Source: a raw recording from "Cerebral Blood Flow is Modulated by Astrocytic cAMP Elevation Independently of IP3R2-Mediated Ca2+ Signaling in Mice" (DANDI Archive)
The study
The authors ask whether a rise in cAMP in mouse cortical astrocytes changes blood vessel diameter, and whether this needs calcium release through the IP3 receptor IP3R2. Astrocyte cAMP, astrocyte calcium or labelled plasma was imaged; startle and whisker stimulation serve as comparisons.

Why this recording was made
It is one of several startle sessions, each in a different mouse, following astrocyte cAMP in awake animals. It was not selected for its content and may be uneventful. Female, 11 weeks, awake; one-photon macroscope view of cortex from above, spanning both hemispheres. Mlc1-driven Pink Flamindo in astrocytes brightens as cAMP rises; vessels are dark, single cells are not resolved. Left: fluorescence, fixed contrast. Right: smoothed change from the first 16 s (mid-grey none, black -2%, white +2%). Blood volume, movement and bleaching (not corrected) also alter brightness; small sideways shifts were corrected. The clip is an excerpt (raw frames 601-1200 of 7440, 4 averaged per frame): 150 frames, 0.8 s apart, 0 to 119.2 s. Startle times are not stored; one probably falls near 24 s, inferred from the series' schedule. Scale not recorded; view may be rotated or mirrored.

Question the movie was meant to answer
Does astrocyte Pink Flamindo brightness change during a startle session in an awake mouse, and if so when, where and in which direction?

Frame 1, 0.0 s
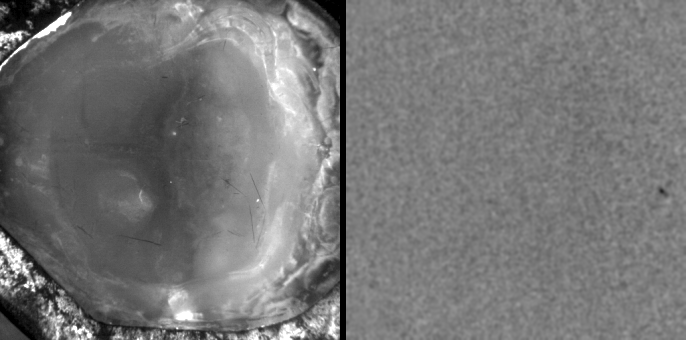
The system is the astrocyte network of an awake mouse's dorsal brain, under the large veins that drain it. Astrocytes tile the tissue, couple through gap junctions and wrap vessels with their endfeet. Their cAMP is set by adenylyl cyclase, driven by Gs-coupled receptors such as β-adrenergic ones, against breakdown by phosphodiesterases. Pink Flamindo brightens when it binds this cAMP, so each patch reports the average over many cells.

From other work, startle makes locus coeruleus neurons release noradrenaline across the cortex. α1 receptors then raise astrocyte calcium quickly, largely through IP3R2, while β receptors can raise cAMP more slowly. In auditory cortex, facial air puffs raised astrocyte calcium without a significant cAMP rise, and cAMP needed longer noradrenergic drive (PMC6981284). A small or absent response would therefore be plausible here. Haemoglobin absorbs the sensor's light, so blood changes can imitate or hide one.

A dark line, probably the sagittal sinus, separates the two cortical hemispheres and meets a dark, forked band, probably the transverse sinuses. The brighter, three-lobed tissue behind that fork is probably colliculi and cerebellum, crossing the midline. The change map is nearly uniform, which is partly built in because this frame belongs to the 16 s baseline, and it does not show that absolute cAMP is low.

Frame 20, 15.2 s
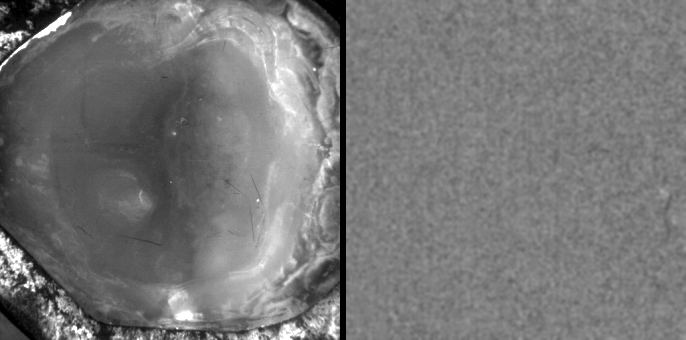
The astrocytes show no lasting cAMP change through these 15 s of presumed quiet wakefulness. The signal swings slowly by about 0.1 to 0.15%, slightly up near 5 s and down near 11 s, in both cortical hemispheres, along the venous sinuses and most of all in the tissue behind them. Because the map is referenced to the average of this same period, a steady rise or fall would still appear as opposite shades early and late, and no such trend is visible.

Steady cAMP does not mean idle enzymes: adenylyl cyclase and phosphodiesterase are probably both active, with synthesis and breakdown roughly matched. A slow swing shared by cortex, sinuses and the tissue behind them is more likely a small fluctuation in blood volume or illumination than coordinated cAMP signalling. A small spot near the window's edge shifts from darker to slightly lighter, but it is so confined that movement at the margin is likelier than astrocyte signalling. This gives a quiet reference, good to roughly 0.15%, before the probable startle near 24 s.

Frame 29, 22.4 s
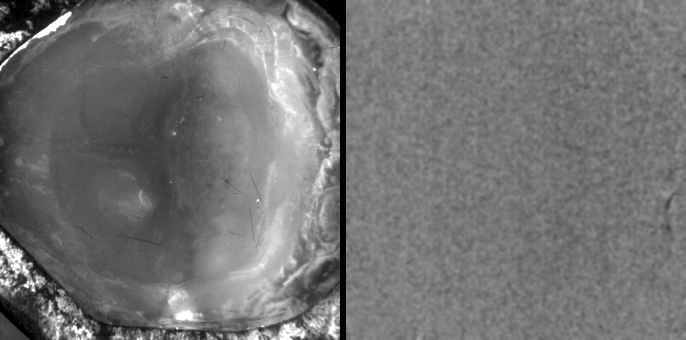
The astrocytes show no cAMP rise as the probable startle time approaches. If anything, the sensor signal sinks very slightly: from about 19 to 20 s the map darkens, and by 21.6 to 22.4 s it is down about 0.25% in the tissue behind the transverse sinuses and about 0.1% in the cortex of both hemispheres. This is just larger than the slow swings seen earlier, so I would treat it as a possible drift rather than a response.

If real, it need not mean that phosphodiesterases are outpacing adenylyl cyclase. A slightly larger blood volume would absorb more light, as can happen with spontaneous arousal or small movements in awake mice, and uncorrected bleaching would also push the signal down, although bleaching should not gather within a few seconds. No vessel pattern emerges to favour blood. The thin mark at the window's margin darkens again, which fits slight movement there. Any startle response would therefore start from a slightly depressed baseline.

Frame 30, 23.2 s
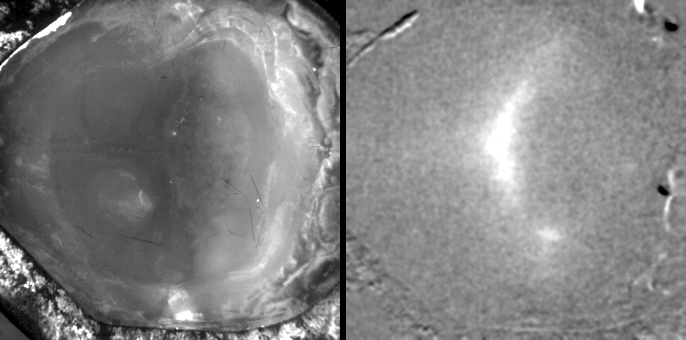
The mouse has probably just startled, and the first change looks vascular and mechanical rather than like astrocyte signalling. Within one 0.8 s step, the region where the sagittal and transverse sinuses meet jumps to the map's +2% limit. The brightening runs along both transverse arms, reaching a separate patch on one of them, and fades forward along the sagittal sinus, giving a sideways Y. Cortex of both hemispheres gains only about 0.4 to 0.6%. Paired light and dark edges appear around the window margin at the same moment, so the head or brain moved.

Noradrenaline acting through β receptors would have to drive adenylyl cyclase before Pink Flamindo brightened, which usually takes seconds, and its diffuse release would not trace the venous sinuses. More probably, the flinch drove blood out of these large veins, so less haemoglobin absorbed the light; in other mice, haemoglobin falls early in a large vein of the sagittal sinus when locomotion starts (PMC11931294). A tissue shift in depth could contribute. Quick reversal would support this; a slower, spreading rise would suggest cAMP. The timing fits the expected startle near 24 s.

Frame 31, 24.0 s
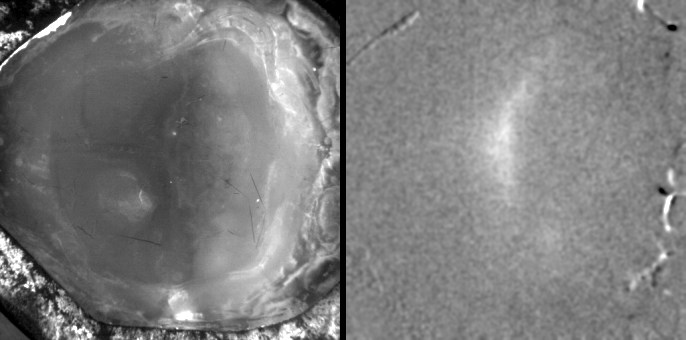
The brightening over the sinuses is already collapsing, which favours blood or tissue returning to place over a cAMP rise in astrocytes. In one 0.8 s step the confluence drops from saturating the map to about 1.2%, while keeping its place and narrow shape, and the patch along one transverse sinus loses more than half its strength. Astrocytes would have to break down cAMP, and Pink Flamindo release it, for a true signal to fall; that normally takes many seconds.

More probably, blood is refilling veins that emptied during the flinch, or the brain is settling back in depth; this view cannot separate the two. The light and dark edges at one side of the window persist, so the brain or head has not fully returned, which could explain the remaining strip. Cortex of both hemispheres falls to about 0.15 to 0.2%, and the tissue behind the sinuses to about 0.3%, with no spreading rise. At about a second after the movement, that does not yet rule out a slower, β-receptor-driven cAMP response.

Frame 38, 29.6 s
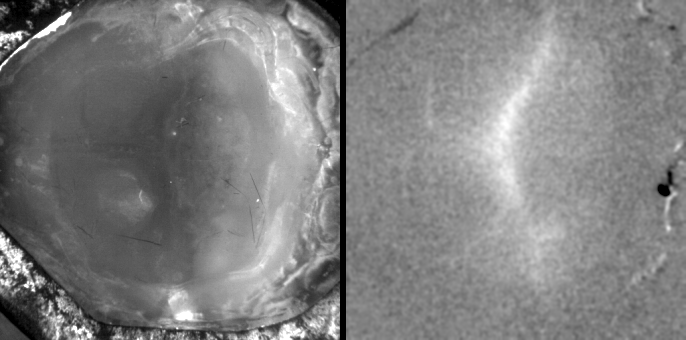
Blood in the venous sinuses is probably changing again, in a slower second phase after the flinch. The confluence fades to about 0.95% at 24.8 to 25.6 s, then climbs steadily to about 1.5% by 29.6 s, and the brightening extends along both transverse arms, so that its V now traces much of the fork. My earlier reading of blood or tissue simply settling back therefore explains only the first dip.

A rise over several seconds suits β-receptor-driven cAMP better than the first flash did, but the shape does not: it follows the veins. A faint curved line also brightens over a dark vessel in one cortical hemisphere, close to the sagittal sinus, which again favours blood. Arousal may have reduced venous blood volume, or increased flow may have sent more oxygenated, less absorbing blood into the sinuses. Cortex gains only about 0.1 to 0.3% over the phase. The tissue behind the sinuses has begun to brighten too, from about 0.2% to 0.4% in the last second or so. Margin marks persist, so displacement could contribute.

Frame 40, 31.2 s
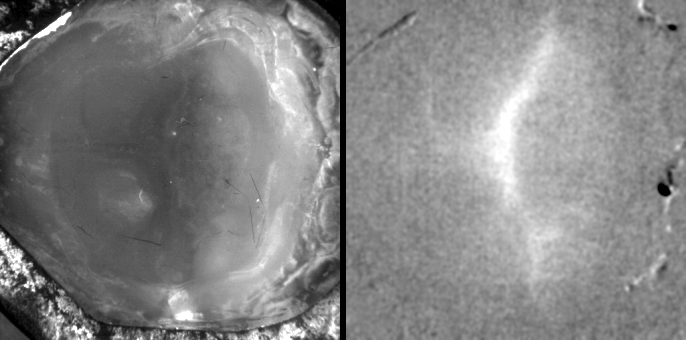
The venous signal is still climbing, now about 8 s after the jolt, and blood in the sagittal and transverse sinuses remains its likeliest source. The confluence brightens over each 0.8 s step until its core reaches the map's +2% limit. The brightening keeps the forked path of the sinuses, sharpening along both arms, as continuous veins would.

A broader rise has also joined it. The tissue behind the transverse sinuses, probably colliculi and cerebellum, climbs from about 0.4% at 29.6 s to 0.7% at 31.2 s, on both sides of the midline. Cortex of both hemispheres rises to about 0.5% and 0.3%, falling off away from the sinuses. This spread could be the start of an astrocyte cAMP response, but it moves in step with the veins, so a shared fall in blood absorption, or light scattered from the bright sinuses, explains it at least as well. Light and dark edges strengthen around the window margin at 31.2 s, so another small movement may have added to the latest step. Cortex far to the front stays within about 0.2% of reference.

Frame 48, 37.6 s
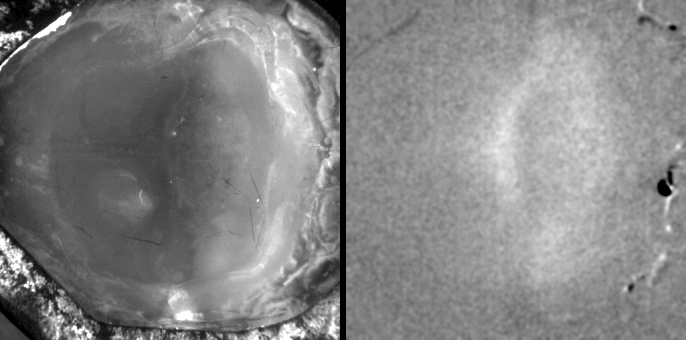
The glia behind the transverse sinuses now show the best candidate for a cAMP rise, while the venous signal proves more transient. The confluence peaks at about 32 s near +1.9%, falls to 1.1% by 35.2 s, rebounds to 1.6% at 36.8 s and weakens again at 37.6 s. Such swings in the fixed path of the sinuses still favour blood or tissue displacement, and margin marks change during the rebound.

The broad brightening behind the sinuses, already 0.8% at 32 s, loses only about a fifth of that as the veins fade, then builds to about 1.0% at 36.8 s, forming an oval across the midline. Its early growth, about 6 to 9 s after the jolt, followed the veins; its relative persistence is new. A delay of seconds and a diffuse shape would suit β-receptor-driven cAMP synthesis, in Bergmann glia and astrocytes if this tissue is cerebellum. Yet its second step coincides with the venous rebound, and cortex of both hemispheres also rises and falls with the veins, peaking near 0.5% and 0.3%. Falling tissue blood volume could do all of this, so persistence beyond the veins' swings is the next test.

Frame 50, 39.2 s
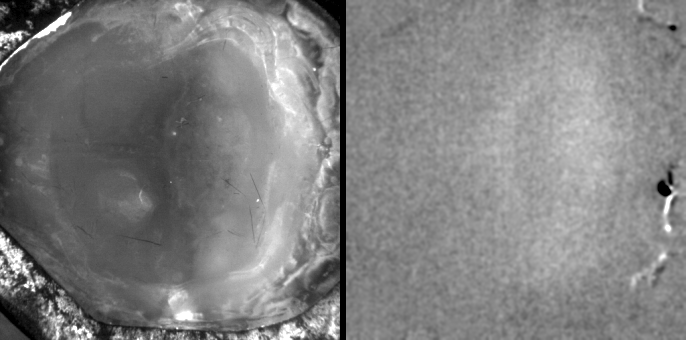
The diffuse brightening behind the transverse sinuses is outlasting the venous signal, so the two probably have at least partly different sources. From 37.6 to 39.2 s the confluence halves, from about 1.3% to 0.65%, and loses its sharp outline, and the patch on one transverse arm fades with it. Blood refilling the sinuses, or tissue settling back, explains such a fast loss better than astrocytes clearing cAMP. Cortex of both hemispheres eases to about 0.2%, as expected if the same disturbance is relaxing there.

What remains is a broad, low glow, now brighter than the sinuses themselves and strongest well behind them, across the midline. That persistence keeps a slow, β-receptor-driven cAMP rise in the local glia plausible, but 1.6 s is a short test. The glow also falls, from about 1.0% to 0.8%, so part of the earlier oval probably belonged to the blood or movement signal. Altered tissue blood volume could still explain the rest, and margin marks show the brain or head is not fully back in place.

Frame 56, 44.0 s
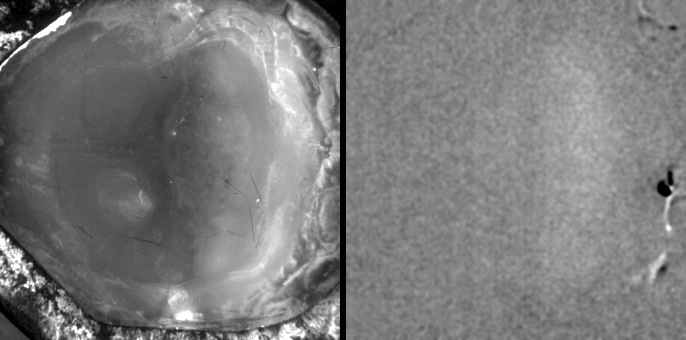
Glia behind the transverse sinuses may be holding a small cAMP rise, now about 20 s after the jolt, though it is fading rather than growing. The glow is still about 0.5% at 44.0 s, down by about a third over 5 s, while the sinuses lose more than half of their remaining signal and cortex of both hemispheres returns to within 0.1% of reference. What is left is a long, soft band over the three-lobed tissue, probably cerebellum, crossing the midline.

The gradual loss would fit phosphodiesterases slowly outpacing a weakening β-receptor drive. In other work, Pink Flamindo signals evoked in cortex by 30 s of noradrenergic stimulation lasted about 38 s (PMC6981284), so the glow's duration is not unreasonable. Bleaching cannot produce brightening, though it could exaggerate the fade. The absence of a matching plateau in cortex is awkward for widespread noradrenaline release, although the sensor looks brighter behind the sinuses. The strongest margin mark lies near this tissue and persists, so a small lasting tilt or depth shift is an alternative, as is slowly recovering blood volume.

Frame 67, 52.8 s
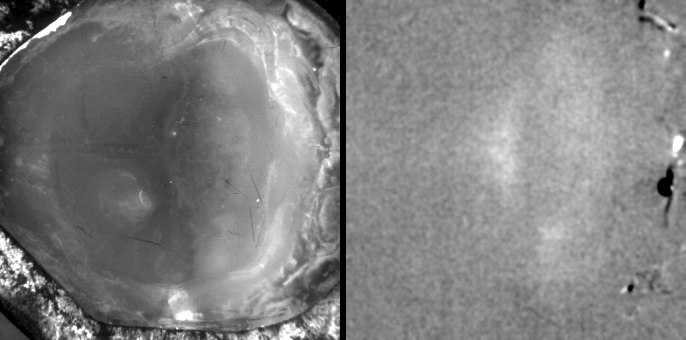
The mouse has probably moved again by 52.8 s, producing another fast disturbance of the venous sinuses. Before it, the glow behind them did not simply hold: it sank to about 0.4% at 46.4 s, then climbed to 0.7% by 51.2 s. The sinuses and the cortex of both hemispheres followed the same course, cortex gaining about 0.2%. A slow swing shared by all these regions more probably reflects blood volume than separate cAMP signals, and it rides on a glow that stays higher only behind the sinuses. A small sustained cAMP elevation there remains possible, as does a lasting fall in local blood volume.

The confluence strip is faint at 51.2 s but clear at 52.8 s, near 1.05%, with a patch along one transverse arm. A light edge at the window margin begins one step earlier, at 52.0 s. This repeats the combination seen at 23.2 s, supporting emptied veins or displaced tissue over cAMP synthesis. Whether a second startle or spontaneous movement caused it cannot be told.

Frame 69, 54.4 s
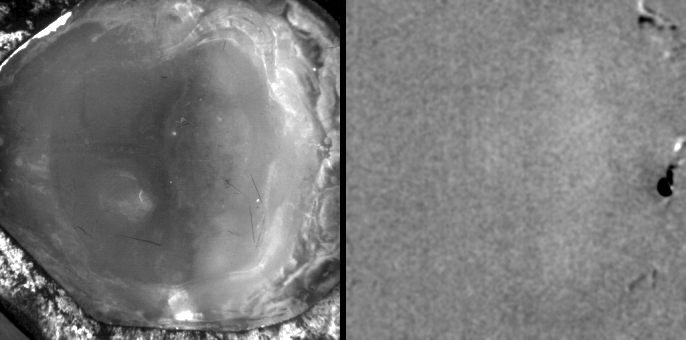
The venous disturbance has emptied out within about 1.6 s, as expected if blood refilled the sinuses or displaced tissue settled back, and too fast for astrocytes to have cleared cAMP. The confluence falls from about 1.05% to 0.65% by 53.6 s and to 0.25% at 54.4 s, and the patch along one transverse arm fades with it. The light margin mark weakens over the same steps, tying this to movement, although the dark one persists, so part of the brain or head is still slightly displaced.

The broad glow behind the sinuses survives, about 30 s after the jolt, but it drops from about 0.75% to 0.45%, below its level before this movement. Cortex of both hemispheres falls at the same time to near reference. A loss that quick and that widespread probably reflects blood returning to tissue as well as veins, so much of the glow's height before and during the movement was not cAMP. The remaining excess over cortex, about 0.4%, is the better candidate. If noradrenaline was released again, a slower β-receptor-driven rise might still take several seconds to appear.

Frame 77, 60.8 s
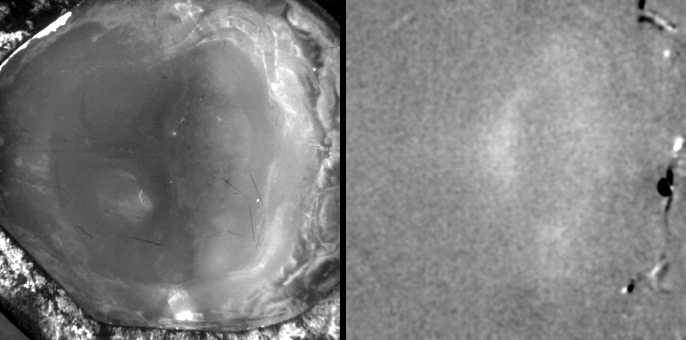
The venous sinuses are being disturbed a third time, while glia behind them show no clear new cAMP rise. The strip over the confluence is indistinct through 59.2 s, returns at 60.0 s and is distinct by 60.8 s at about 1.0%, with the patch along one transverse arm. The light margin mark grows over the same steps, so movement emptying veins or shifting tissue remains likeliest. This comes exactly 8 s after the 52.8 s disturbance, so a repeated behaviour could be pacing it, but two events are too few to tell.

Between the two, the glow dips to about 0.35% at 55.2 s and recovers to about 0.55% by 59.2 s, and cortex of both hemispheres rises by about 0.1% alongside it. This looks like tissue blood volume rising after the movement and then easing, as before. The glow stays separated from the sinuses by less bright tissue, supporting two partly different sources. A small, sustained cAMP elevation remains possible, but so does a lasting change in blood volume or tissue position. Cortex shows no sustained rise of its own.

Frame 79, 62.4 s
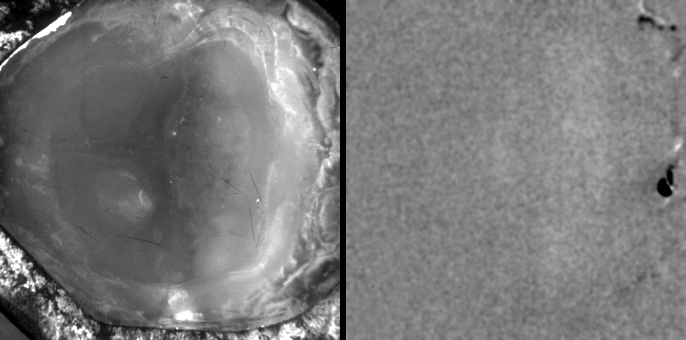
The third venous disturbance has reversed within about 1.6 s, so refilling of the sinuses or tissue settling back again explains it better than astrocytes breaking down cAMP. The confluence falls from about 1.0% to 0.7% by 61.6 s and to 0.23% at 62.4 s, and the patch along one transverse arm fades with it. The light margin mark shrinks over the same steps, which links the recovery to movement, though the strongest dark mark remains.

The glow behind the sinuses loses more than half its strength at the same time, from about 0.7% to 0.33%, and is now only a faint band. Cortex of both hemispheres drops to reference with it. Such a quick, widespread loss means that part of the glow was shared blood or displacement signal, so I separated the two sources too cleanly at 60.8 s. Any cAMP rise that remains is small, about 0.3% above cortex. No delayed increase in that excess has appeared about 10 s after the 52.8 s movement.

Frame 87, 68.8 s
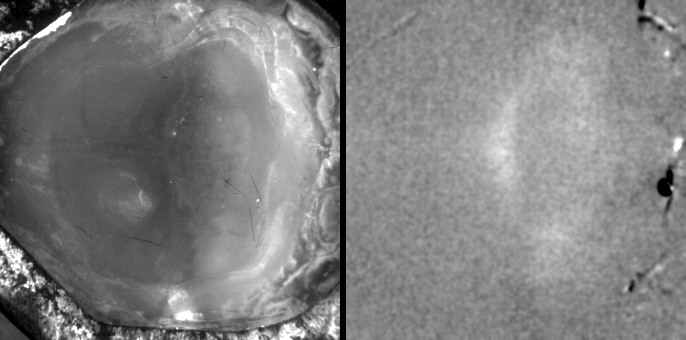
The venous sinuses are disturbed a fourth time, again too abruptly for cAMP synthesis. The strip is indistinct through 67.2 s, barely hinted at by 68.0 s and clear one step later at about 1.1%, with the patch along one transverse arm and a light edge returning at the window margin. Movement emptying veins or shifting tissue remains likeliest. The last three disturbances peak 8 s apart, so a repeated behaviour or a slow bodily rhythm could pace them; three events are few, but the return of the same margin mark each time favours repeated movement.

The glow behind the sinuses recovers from about 0.3% at 63.2 s to 0.5% by 65.6 to 68.0 s, before the strip returns. Cortex of both hemispheres recovers by about 0.2% in the same interval. The glow's loss at 62.4 s was therefore not all permanent, but a recovery shared with cortex points to blood volume rather than renewed cAMP synthesis. The excess over cortex stays near 0.3%, which keeps a small, sustained cAMP elevation possible there.

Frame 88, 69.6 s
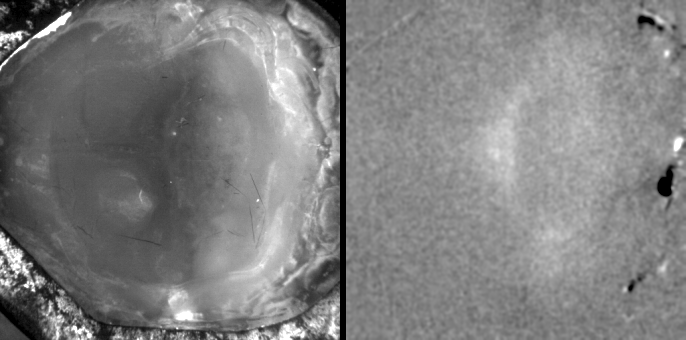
The venous sinuses remain largely emptied or displaced a second after the fourth disturbance appeared, and have barely begun to recover. In one 0.8 s step the confluence falls only from about 1.1% to 1.0%, and the patch along one transverse arm fades by a similar fraction, so the two still behave as parts of one venous system. The light margin mark holds its strength, suggesting that the movement is continuing rather than over. At 52.8 and 60.8 s the confluence had already lost about a third of its signal one step later, so this event is slightly more prolonged. It is still too brief and too confined to the veins to suit cAMP.

Behind the sinuses, the glia show no new rise: the glow eases from about 0.7% to 0.6%. Cortex of both hemispheres slips by a similar small amount. A small sustained cAMP elevation is neither strengthened nor excluded.

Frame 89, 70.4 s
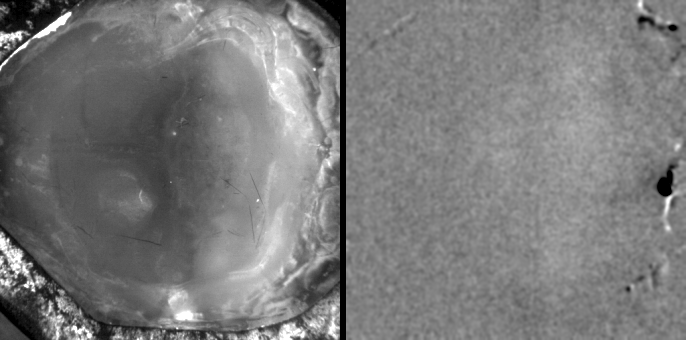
The venous sinuses have refilled, or the tissue over them has settled, completing the fourth disturbance within about 1.6 s of its clear appearance. The confluence barely changed over the previous step but falls from about 1.0% to 0.3% in this one, along with the patch along one transverse arm. Astrocytes clearing cAMP would not normally erase a signal so abruptly.

The margin marks switch in the same step: the light edge that accompanied the strip nearly vanishes, and the pattern seen between disturbances returns, while the strongest dark mark stays. The veins therefore empty and refill in time with the movement, although this view cannot say whether pressure on the veins, a change in body posture or a depth shift is the link.

A faint, broad glow of about 0.37% remains behind the sinuses, down from 0.62%, while cortex of both hemispheres is back at reference. It leaves room for a very small cAMP elevation in the local glia, but equally for altered blood volume or tissue position.

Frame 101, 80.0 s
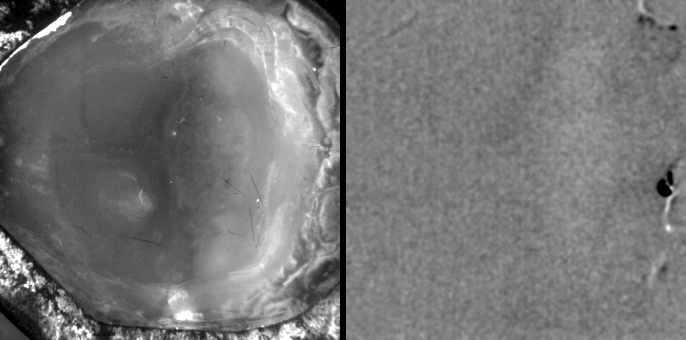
Glia behind the transverse sinuses may still hold a very small cAMP elevation, now over 55 s after the jolt, but it is lower than before and nothing new has built up. The glow is about 0.25 to 0.35% from 71 to 74 s and 0.17% by 80.0 s. It remains a soft band across the midline, above a cortex that is at or just below reference. Lasting blood-volume or tissue-position changes would look the same, as the strongest margin mark also remains.

The venous sinuses are disturbed weakly a fifth time. At 76.0 to 76.8 s the confluence lifts from near zero to about 0.4%, with a faint strip and a patch along one transverse arm, and the glow and cortex lift with it; all fall again by 78.4 s. This peak is 8 s after the fourth, so the spacing has held for four events, which strengthens a repeated behaviour or bodily rhythm. The light margin mark that marked the stronger events does not return, so less movement may have sufficed.

By 80.0 s the sinuses and nearby cortex are about 0.1% below reference. Slightly more blood, or bleaching, is likelier than a local cAMP fall.

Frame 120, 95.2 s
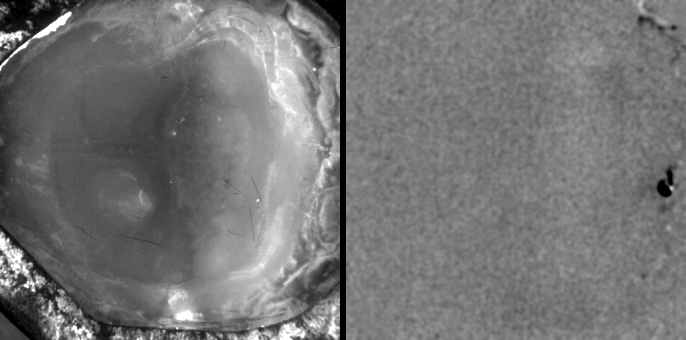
The small elevation that glia behind the transverse sinuses may have held is draining away, about 70 s after the jolt. The glow is a soft band of about 0.2% at 82.4 s, lies between 0.1 and 0.17% from 88 to 92.8 s, and by 95.2 s is about 0.05%, clearest toward one side of that tissue. This continues the slow decline seen between disturbances since about 40 s. A decline on this scale would suit phosphodiesterases outpacing weakened cAMP synthesis, but blood volume slowly returning, or bleaching pulling the signal down, would look much the same. Cortex of both hemispheres slips to about 0.1% below reference by 95.2 s, so a part of the late fall is shared.

No distinct strip forms over the venous sinuses. They lift by only about 0.1% at 86.4 to 87.2 s and then dip, so the 8 s series did not clearly continue. Movement probably still shifts the brain or head slightly, because margin marks change without any strip, and the strongest dark mark persists. No widespread astrocyte response has emerged.

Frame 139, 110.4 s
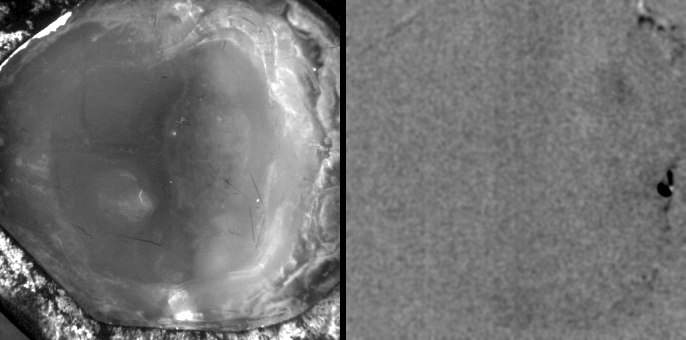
The glia behind the transverse sinuses have returned to their reference signal, and the glow as a whole reached it by about 97 s, some 74 s after the jolt. By 110.4 s that tissue and the cortex of both hemispheres sit together about 0.1% below reference, with at most a trace of remnant toward one side. This completes the slow decline. If the glow was cAMP, phosphodiesterases have cleared it, but uncorrected bleaching could hide a residual elevation, and recovering blood volume would give the same return. The small deficit everywhere is more likely bleaching or blood than a fall in cAMP.

Behind the glow, near the rear edge of the window on one side, a small soft patch has darkened gradually, reaching about 0.3% below reference by 100 s and holding near there. So confined a dimming more probably reflects local blood or tissue position than glia lowering cAMP.

The venous sinuses show no new strip, so the 8 s series has lapsed. The strongest margin mark persists although the glow has gone, so a lasting sideways shift alone is unlikely to have produced it.

